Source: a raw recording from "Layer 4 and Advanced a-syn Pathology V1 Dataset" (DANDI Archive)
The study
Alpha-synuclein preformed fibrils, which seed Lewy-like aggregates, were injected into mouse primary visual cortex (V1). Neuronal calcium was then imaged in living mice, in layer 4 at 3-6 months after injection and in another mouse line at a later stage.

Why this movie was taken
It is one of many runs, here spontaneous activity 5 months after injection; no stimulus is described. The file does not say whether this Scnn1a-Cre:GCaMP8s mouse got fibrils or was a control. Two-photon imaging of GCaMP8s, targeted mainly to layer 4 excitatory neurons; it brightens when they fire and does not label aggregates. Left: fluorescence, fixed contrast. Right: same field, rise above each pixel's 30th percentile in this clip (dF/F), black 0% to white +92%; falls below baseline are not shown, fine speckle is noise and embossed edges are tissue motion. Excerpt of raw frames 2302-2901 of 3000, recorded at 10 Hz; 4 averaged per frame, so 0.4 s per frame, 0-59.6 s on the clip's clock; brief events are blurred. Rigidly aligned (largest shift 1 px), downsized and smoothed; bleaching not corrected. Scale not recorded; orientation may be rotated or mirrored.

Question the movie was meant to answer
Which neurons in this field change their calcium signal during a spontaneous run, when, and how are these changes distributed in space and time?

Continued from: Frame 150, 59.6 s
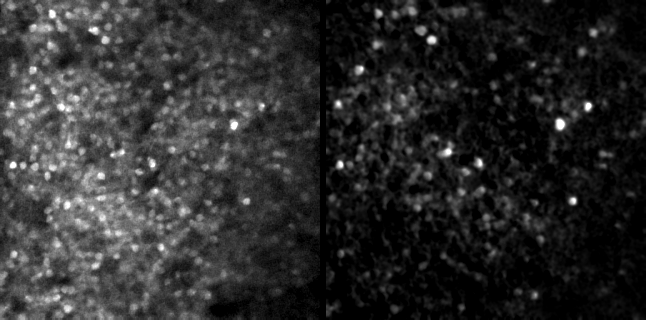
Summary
Layer 4-targeted excitatory neurons in V1 excite one another and receive thalamic input; spiking admits calcium and brightens GCaMP8s, and calcium clearance dims it. Throughout the minute, activity changed cell by cell and most somata stayed near baseline; even at the peak, only about a fifth of some 420 soma-sized sites with activity were raised together. About 10 scattered neurons were strongly active at 0 s. Loose groups joined at 4.0-5.2 s and 11.6-13.6 s. Broad recruitments came at 21.2-23.6 s and, largest and longest, 33.2-37.2 s, each staggered and followed by dispersal; a one-frame surge at 30.0 s interrupted the quieter spell between them. From 38.4 s, a few neurons held calcium for many seconds, probably through repeated spiking. Activity reached its minimum at 53.6 s. About five neighbours rose nearly together at 54.0-54.8 s, and about 30 neurons were strongly raised at the end. Diffuse signal repeatedly came and went. It did not follow sideways tissue movement, rose everywhere in one direction and varied locally with nearby somata, so neuropil calcium probably explains much of it; axial motion was not measured and may contribute.

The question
The movie answers this partly. It shows clearly that individual neurons change at different times: different scattered sets stand out at 0, 14.4, 38.4 and 59.6 s, and close neighbours diverge at 14.4 and 59.6 s. Local co-activation is best supported at 22.0-22.4 and 54.0-54.8 s, and broader recruitment at 23.2 and 33.2-37.2 s. The largest recruitment exceeds what independently timed cells would give, yet nearby cells are only weakly correlated overall. No strong, synchronous volley of somata fills the field. Weak rises, silence during field-wide dimming and the dim side are uncertain because of possible axial motion, poorer signal and the clip-based baseline. Spike counts and exact order within 0.4 s cannot be read, nor can any effect of alpha-synuclein.

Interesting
1. About 20 cells are raised at both 24.8 and 59.6 s, where about 8 would be expected by chance, including the left-edge pair, a central cell and several on the right. This could be a recurring ensemble. Confidence is moderate for the overlap, low for its cause, since these two moments were chosen after viewing and a returning focal plane could favour the same cells. Test with motion-corrected traces from the full run against time-shifted surrogates.

2. Some neurons hold calcium for several seconds (39.6-46.0 s), although GCaMP8s halves in about 200 ms in mouse brain (PMC10060165), while others fade quickly. Sustained or tapering spiking is likeliest, but slow clearance or altered calcium handling is possible. Confidence is high for the difference, low for its cause. Test with targeted electrophysiology during imaging, then compare known fibril and control animals, with aggregate staining.

3. Neighbours co-activate briefly at 54.0-54.8 s, with a faint shared glow. They may share thalamic input or excite one another. Confidence is moderate for co-activation, low for mechanism. Test whether it recurs in the full run, then image thalamic axons alongside or stimulate single cells by holographic optogenetics.

